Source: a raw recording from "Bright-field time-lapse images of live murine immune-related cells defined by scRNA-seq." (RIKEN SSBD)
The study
Single live mouse cells were filmed in bright field, then isolated by an automated cell picker and profiled by single-cell RNA sequencing, which gave each cell its type. One set covers three cell lines (T cell, leukemia, hematopoietic progenitor); the other covers primary peripheral blood mononuclear cells (CD4+ T, CD8+ T and B cells).

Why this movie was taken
It is one of many recordings in the blood-cell set, made to pair label-free images of a cell with its sequenced type; it was not chosen for any event. It shows one primary B cell. No treatment, stimulus or control is recorded; medium, temperature and substrate are unknown. Imaging: Nikon Ti2-E, 20x objective, one focal plane, 30 frames 1 min apart (0 to 29 min). Grey levels are optical contrast and depend on focus; there is no fluorescent marker. The single panel is a 32 x 32 µm crop, enlarged 4x from 100 x 100 px (0.08 µm per pixel as shown), so fine detail is limited. Contrast is fixed; no frames were dropped or averaged. The crop appears re-centred on the cell (inferred), so travel cannot be measured. Any other cell in view is of unknown type.

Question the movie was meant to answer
No specific question is recorded for this movie. A neutral one is: what are the cell's size, outline and internal bright-field texture, and do they change over 29 min?

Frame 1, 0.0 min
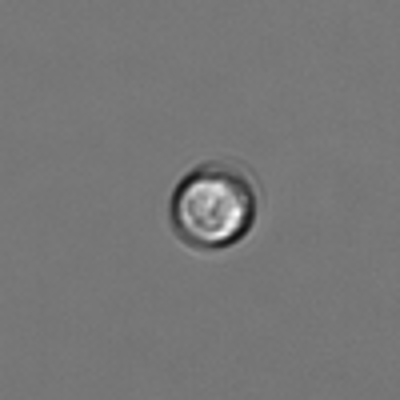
This cell is a primary mouse B lymphocyte from blood, identified by its transcriptome after filming. A resting B cell is mostly nucleus: dense chromatin fills it, leaving a thin rim of cytoplasm with few mitochondria and little secretory machinery. Beneath the plasma membrane, a contractile actomyosin cortex, tied to the membrane by ERM proteins, holds the cell round and anchors short microvilli. In other work, antigen or chemokine loosens these ties and reorganises the actin so the cell can spread or crawl, while full activation enlarges it over many hours. No stimulus is recorded here, so the movie samples baseline behaviour: whether size, outline and internal texture hold steady for 29 min.

The cell now looks compact, rounded and intact. It is about 7 µm across, as expected for a small, unactivated lymphocyte, and it has no spread lamella or trailing uropod, so it is neither spreading nor visibly polarised for crawling. The mottled interior probably reflects clumped chromatin and nuclear folds, although focus also shapes this texture. The rim is slightly uneven: on one flank, a small granular patch lies between the bright interior and the edge, perhaps a thicker pocket of cytoplasm holding organelles, or a low membrane bulge. No neighbouring cell is in view to provide contact signals.

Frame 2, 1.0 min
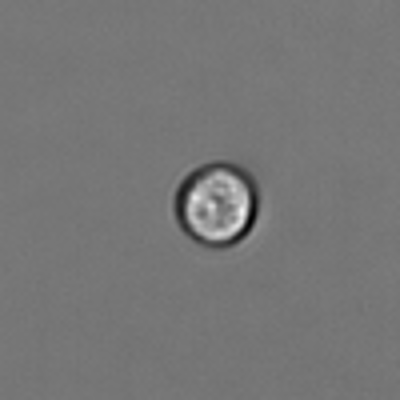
The B cell keeps its size, about 7 µm, but its edge has become more even and its interior has a new pattern within one minute. The granular patch on the flank is no longer visible, and neither is the faint lip just outside the rim beside it. If these were a low membrane bulge, the actomyosin cortex could have pulled it back, since in other cells blebs and small ruffles retract in about a minute. They could equally have turned out of view.

Turning would also explain the interior, where several separate dark spots now replace the earlier mottling. Clumped chromatin is not expected to reorganise across a whole nucleus this fast, so probably the loosely attached cell rolled, or its nucleus rotated; a small change in focus could contribute. The cell has neither swollen nor elongated, so nothing here indicates spreading, activation or loss of volume control.

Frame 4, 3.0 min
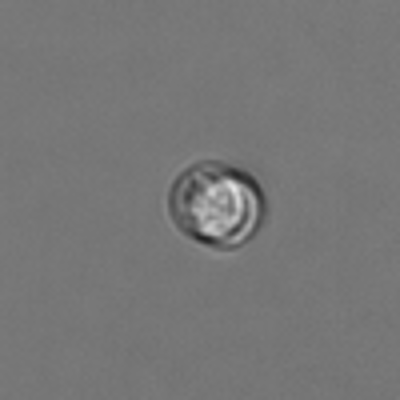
The B cell now appears as two overlapping round outlines rather than one, so its surface may not have bulged at all. Faint lips outside the dark rim at 2 min were the first sign. By 3 min a pale, thin-edged zone stands out on each of two opposite flanks, one granular and one a smooth crescent, and the projected outline has lengthened from about 7 to about 8 µm. Two circles of the cell's own size, offset by about 1.3 µm, account for most of this pattern: the arc inside the smooth crescent can be read as the far edge of the opposite circle, and the edge is dark where the circles coincide but less than half as dark where each stands alone.

A loosely attached cell that shifted while the image was being formed would look like this, and so might a second rounded cell lying partly over it. Broad paired blebs remain possible, with pressure pushing cytoplasm out where membrane separates from the actomyosin cortex, and the dark granules may still be organelles. However, two blebs arising together, directly opposite and each completing a circle of the cell's size, would be a coincidence. The frame therefore does not show that the cell gained volume, ruffled or began to spread, and the bright central body remains intact.

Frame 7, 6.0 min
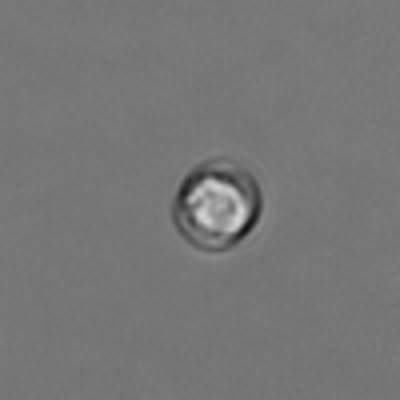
The B cell loses its doubled outline and then shows it again along a different axis. At 4 min two round outlines still overlap, offset by about 1.2 to 1.5 µm, with the granular zone paler and the opposite crescent broader. By 5 min a single thick dark rim surrounds a compact cell about 7 µm across, with only a faint lip on one flank. By 6 min pale, thin-edged pockets stand out again, but their axis has turned by roughly 80°, and the cell looks nearly 8 µm long.

The timing alone would allow blebbing, since in other cells a bleb expands in 10 to 30 s and is drawn back over 1 to 2 min as a new actin cortex contracts (PMC4632591). But the 6 min pattern again fits two circles of the cell's size, so a loosely held cell shifting in different directions between frames, or a second cell changing place over it, explains the vanishing and return at least as well. Myosin-driven retraction is therefore not shown. The intact, refractile body, probably mainly nucleus, shows no fragmentation, and the return to 7 µm at 5 min argues against passive swelling.

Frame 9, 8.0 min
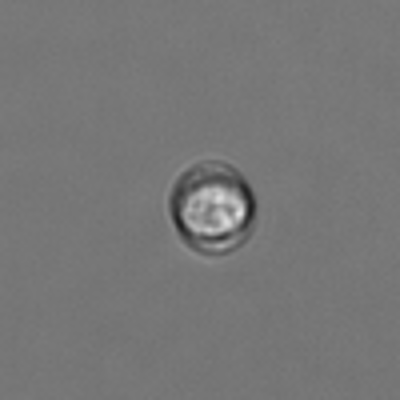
The B cell keeps its doubled outline for two more minutes, so whatever produces the paired pockets now persists. Their axis swings by about 50° between 6 and 7 min, then holds through 8 min. By 8 min they face each other across the bright body, one containing dark, grainy material and the other a clear crescent outside a sharp inner arc. The outline is nearly 8 µm long but about 7 µm across the dark sides, and the bright body looks oval, about 5 by 4 µm, with its flatter sides toward the pockets.

That shape is what two overlapping rounded bodies would produce: where they overlap, a lens lies across the line joining them. Two circles of the cell's size, about 1 µm apart, still describe the outline well, so the oval need not be a squeezed nucleus. A truly elongated cell, with cytoplasm on both sides of its nucleus, fits this frame about as well and cannot be excluded. Short-lived, independent blebs fit the persistence less well. The changing internal spots could reflect rotation, the overlap itself, or focus; none shows sustained swelling.

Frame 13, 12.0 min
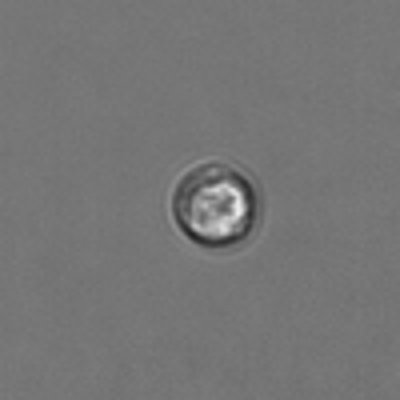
The B cell's doubled outline turns once more and then fades, leaving a compact, nearly round cell. Between 8 and 9 min the granular pocket, the clear crescent opposite and the long axis of the oval body all swing the same way by roughly 25 to 30°. If the cell were elongated, this would be a turn of the whole cell. If two round outlines overlap, it means only that the direction of their offset changed, and the pockets and oval body would move together for that reason. Cortical weak spots arising independently would not be expected to stay aligned in this way.

The crescent fades by 10 min and leaves a faint lip at 11 min, when the cell is briefly egg-shaped. By 12 min the dark rim is nearly round, with only a trace of an outer line on another flank. Grainy material remains on one side of the bright body, probably mainly nucleus, which sits off-centre. This could be thicker cytoplasm holding organelles, although the last of the overlap could give the same lopsided look. The cell is again about 7 µm across, with no fragmentation or lasting swelling.

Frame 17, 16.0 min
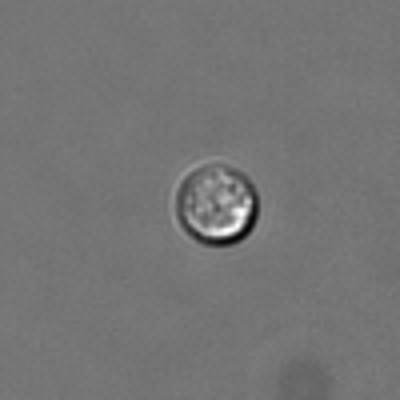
The B cell now shows one clean, compact, nearly round outline for the longest stretch so far, about 7 µm across from 13 to 16 min. The exception is 15 min, when one flank flattens between shallow corners and a pale zone briefly shows at the edge, so the cortex or the cell's tilt is still shifting. The grainy cytoplasm has left the flank by 13 min, and fine mottling extends almost to the rim; organelles may now lie above or below the nucleus. The cell has probably settled, or has been left by an overlapping neighbour, since no second outline remains.

The optics changed as well: the rim has become much darker on one side than the other, with a bright arc inside that same side in every frame. The arc is therefore probably largely refraction rather than a structure carried round, and a focus shift may contribute to the cleaner outline, so rounding by cortical tension is not established. The mottling changes between frames, consistent with rolling. A blurred disc comes into view about 16 µm away at 15 min and stays there at 16 min, too far for contact. The cell shows no sustained swelling, spreading or fragmentation.

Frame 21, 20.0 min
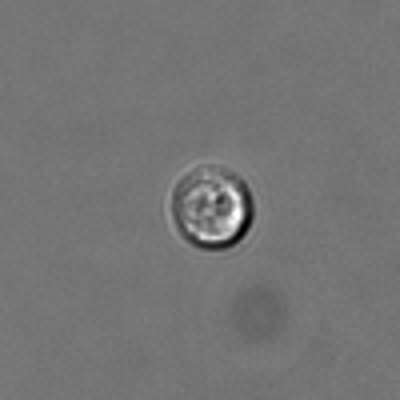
The B cell keeps its round outline, about 7 µm across, while its contents become lopsided. A layered zone appears inside one flank at 17 min. By 18 min the bright body, probably mainly nucleus, is clearly set off-centre, with a pocket of granules beside it. A bright granule stays in nearly the same place at 19 min, and at 20 min a grainy, thin-edged zone lies along that flank. With only one outline present, an off-centre nucleus with organelles gathered on one side is now a better reading than it was at 12 min, and rolling probably hides and reveals it. Slow cytoplasmic rearrangement remains possible. The dark spot now over the body could be clumped chromatin or an overlying organelle.

The blurred disc, about 4.5 µm wide, draws closer, by roughly 5 µm between 19 and 20 min alone, but leaves a clear gap of about 3 µm. It could be a floating cell or debris at another depth, or a fixed shadow the B cell is approaching, so it does not show contact.

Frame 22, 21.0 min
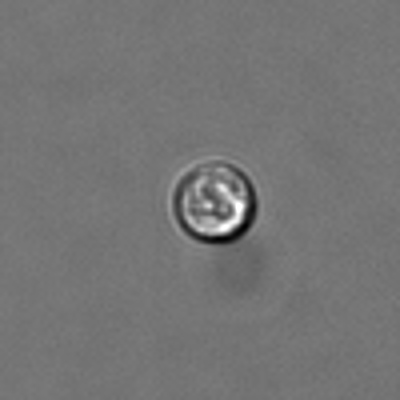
The B cell again hides its lopsided side: within a minute the grainy, thin-edged zone gives way to a continuous dark rim around a nearly circular cell, still about 7 µm across. Inside, a curved dark band replaces the previous spots, and a bright oblique streak sets off a small pocket with a dark granule near the former grainy flank. This pocket may be the same organelle-rich cytoplasm seen from another angle. Such a complete change favours rolling over chromatin rearrangement, though retraction of the thin edge or a focus shift could contribute.

The blurred disc is now about 3.5 µm closer, and its margin reaches the cell's edge in projection. If the disc is fixed, a B cell rolling that far would turn by about 60°, enough to explain its new interior. Without a leading edge or uropod, passive drift seems likelier than crawling. The disc lies out of focus, so contact is unproven, and the B cell does not flatten or reach toward it.

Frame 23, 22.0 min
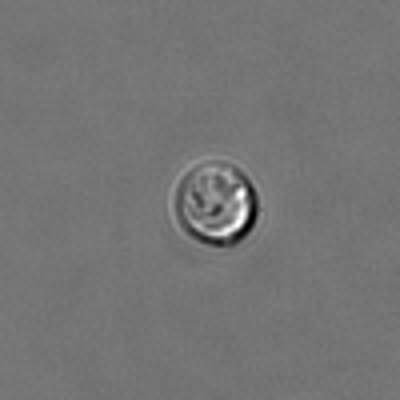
The B cell stays compact, still about 7 µm across, but its smooth outline gains a shallow corner on the flank that faced the blurred disc. The corner could be a small cortical bulge or local tension, or a blunt end of the cell tilting into profile. It resembles the brief corners at 15 min, so one frame does not show polarisation or a response to the disc.

Two separate dark bodies and faint arcs replace the curved band inside, while the bright streak gives way to a bright spot near the rim. Another turn of the whole cell probably moved chromatin clumps and organelles through the focal plane; the softer, paler rim on the opposite flank suggests that tilt or focus also contributes.

The disc is no longer visible. It may have passed above or below the cell, or drifted out of focus, so contact remains unproven. The B cell shows no spreading, swelling or fragmentation.

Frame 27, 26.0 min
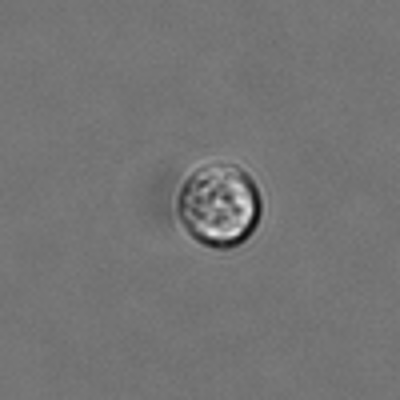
The B cell settles back into a compact, nearly round form about 7 µm across, and its contents keep turning over beneath a stable outline. The corner seen at 22 min softens by 23 min and is gone by 24 min. A blunter one appears on another flank at 25 min and is gone by 26 min. Such brief corners at changing sites fit small shifts in cortical tension or tilt, not a polarity axis being built or a response to the disc.

Inside, a few large dark bodies give way to many small ones spread almost to the rim, with no thick granular pocket on either flank. This resembles the 13 to 16 min view, so the off-centre nucleus is probably hidden again by rolling, although focus also affects the grain.

A faint shadow lies beside the cell from 23 min and shifts around its flank. It may be the earlier disc, which would mean it lingered nearby at another depth; contact is still unproven.

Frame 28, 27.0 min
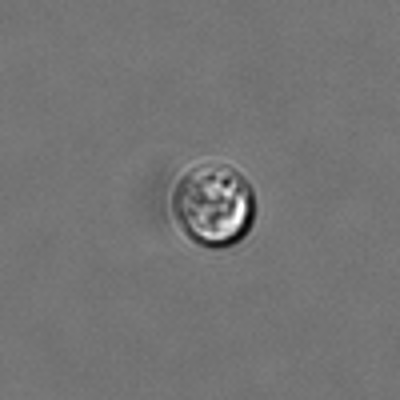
The B cell keeps its round, roughly 7 µm outline, but within a minute its contents become lopsided again. Fine, evenly spread mottling gives way to larger dark patches, two compact dark spots near one end, and a smooth grey band up to about 1 µm wide inside the flank facing the faint shadow. The band probably marks cytoplasm beside an off-centre nucleus, and the spots could be organelles or chromatin clumps. Another roll, revealing the asymmetry hidden at 26 min, explains this better than rapid rearrangement of the nucleus, but tilt or focus could widen the band.

The inner arc opposite the band brightens on its usual side, which fits refraction by the rounded cell rather than new material. The shadow stays beside the same flank, now with a faint curved border, consistent with a rounded object at another depth. The B cell neither flattens against it nor extends toward it, so there is still no evidence of contact.

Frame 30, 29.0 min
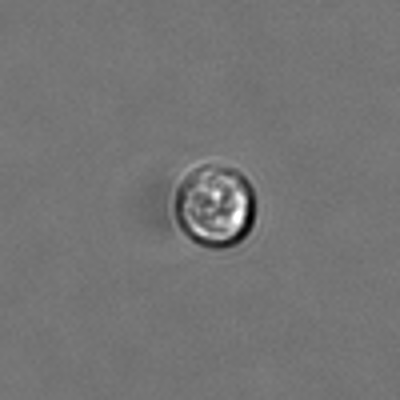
The B cell ends compact and nearly round, about 7 µm across, and its contents turn together. At 28 min the bright body, probably mainly nucleus, still sits off-centre, with a grey, grainy zone along the flank near the shadow, but the two dark spots are gone. By 29 min that zone has narrowed into a more continuous dark rim. The bright spot near the middle and the dark patches around it keep their arrangement but have swung by about 40° in the minute, while the bright arc inside the rim stays on its usual side.

This is the clearest sign of rotation so far, because a focus change or rearranging chromatin would not carry the whole pattern round unchanged. It covers the central few micrometres, so the nucleus could have turned inside the cell, but a turn of the whole loosely held cell is simpler. The fixed arc is therefore probably refraction. The shadow keeps nearly the same distance, so the cell rotates roughly in place here unless both drift together; rolling across the substrate is not needed. Contact remains unproven.

Over 29 min the early doubled outlines left no lasting swelling, spreading or fragmentation. This fits an intact, unactivated lymphocyte, but cannot prove viability or resting state.

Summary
A small B lymphocyte is mostly nucleus wrapped in thin cytoplasm, held round by an actomyosin cortex under its membrane. This cell stayed about 7 µm across and turned rather than changing shape in any proven way. Between 2 and 9 min it showed pale pockets on opposite flanks and looked up to about 8 µm long, apart from a compact view at 5 min. Two circles of the cell's own size, about 1 to 1.5 µm apart, describe most of this pattern. The cell therefore probably shifted while the image formed, or a second rounded cell lay over it; true bulges are possible but not shown. The second outline faded over 10–12 min.

From 13 to 29 min the cell had one nearly round outline, with brief corners at 15, 22 and 25 min. Its interior kept changing: an off-centre body beside grainy cytoplasm was visible at 18–20 and 27–28 min and hidden at 13–16 and 24–26 min. From 28 to 29 min the central pattern swung as a unit by about 40°, direct support for rotation. A blurred disc entered at 15 min and came near at 20–21 min without proven contact. The cell did not spread, crawl visibly or fragment.

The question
The movie answers it partly. Projected size is clear when the outline is single: about 7 µm across at 0, 16, 22 and 29 min. The lengthening to about 8 µm at 3, 4, 6 and 8 min coincides with doubled outlines, so it is not a safe measure of cell size or shape. The outline was nearly round from 13 min, and no lasting enlargement was seen. Internal texture changed throughout, often within a minute, as at 20–21 and 26–27 min. Rotation is demonstrated for 28–29 min and likely elsewhere, but one focal plane cannot separate rolling, organelle movement and focus drift in the other intervals; the rim also became one-sided from about 12–13 min, which suggests an optical or focus change. Volume, viability and activation state were not measured, and one cell cannot represent B cells generally.

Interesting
1. The cell showed paired outlines at 2–9 min, then a single round one. A loosely held cell that jittered and then settled would explain this, as would a neighbour drifting off; a cortex that relaxed and regained tension is the less likely alternative. Early doubled outlines also occur in two other lymphocyte movies of this set. I am fairly sure of the overlap and unsure of its source. Short-exposure z-stacks with membrane and F-actin labels would separate these.

2. Grainy cytoplasm repeatedly appeared on one side of the bright body. It may mark a lasting internal axis, with the nucleus off-centre and organelles clustered around the centrosome, in a cell that looks unpolarised outside. My confidence is moderate for the asymmetry after 17 min and low for the organelles. Live 3D imaging with nuclear, mitochondrial and centrosome markers would test it.

3. The central pattern turned by about 40° in one minute at 28–29 min, with the outline round and the neighbouring shadow nearly stationary. The cell may be weakly attached and rotating, driven by flow or by its own cortex. I am confident of the turn, less so that the whole cell rather than only its nucleus rotated, and unsure of the drive. Tracking surface-bound beads in still medium, with dead cells and actin-inhibited cells as controls, would distinguish these.

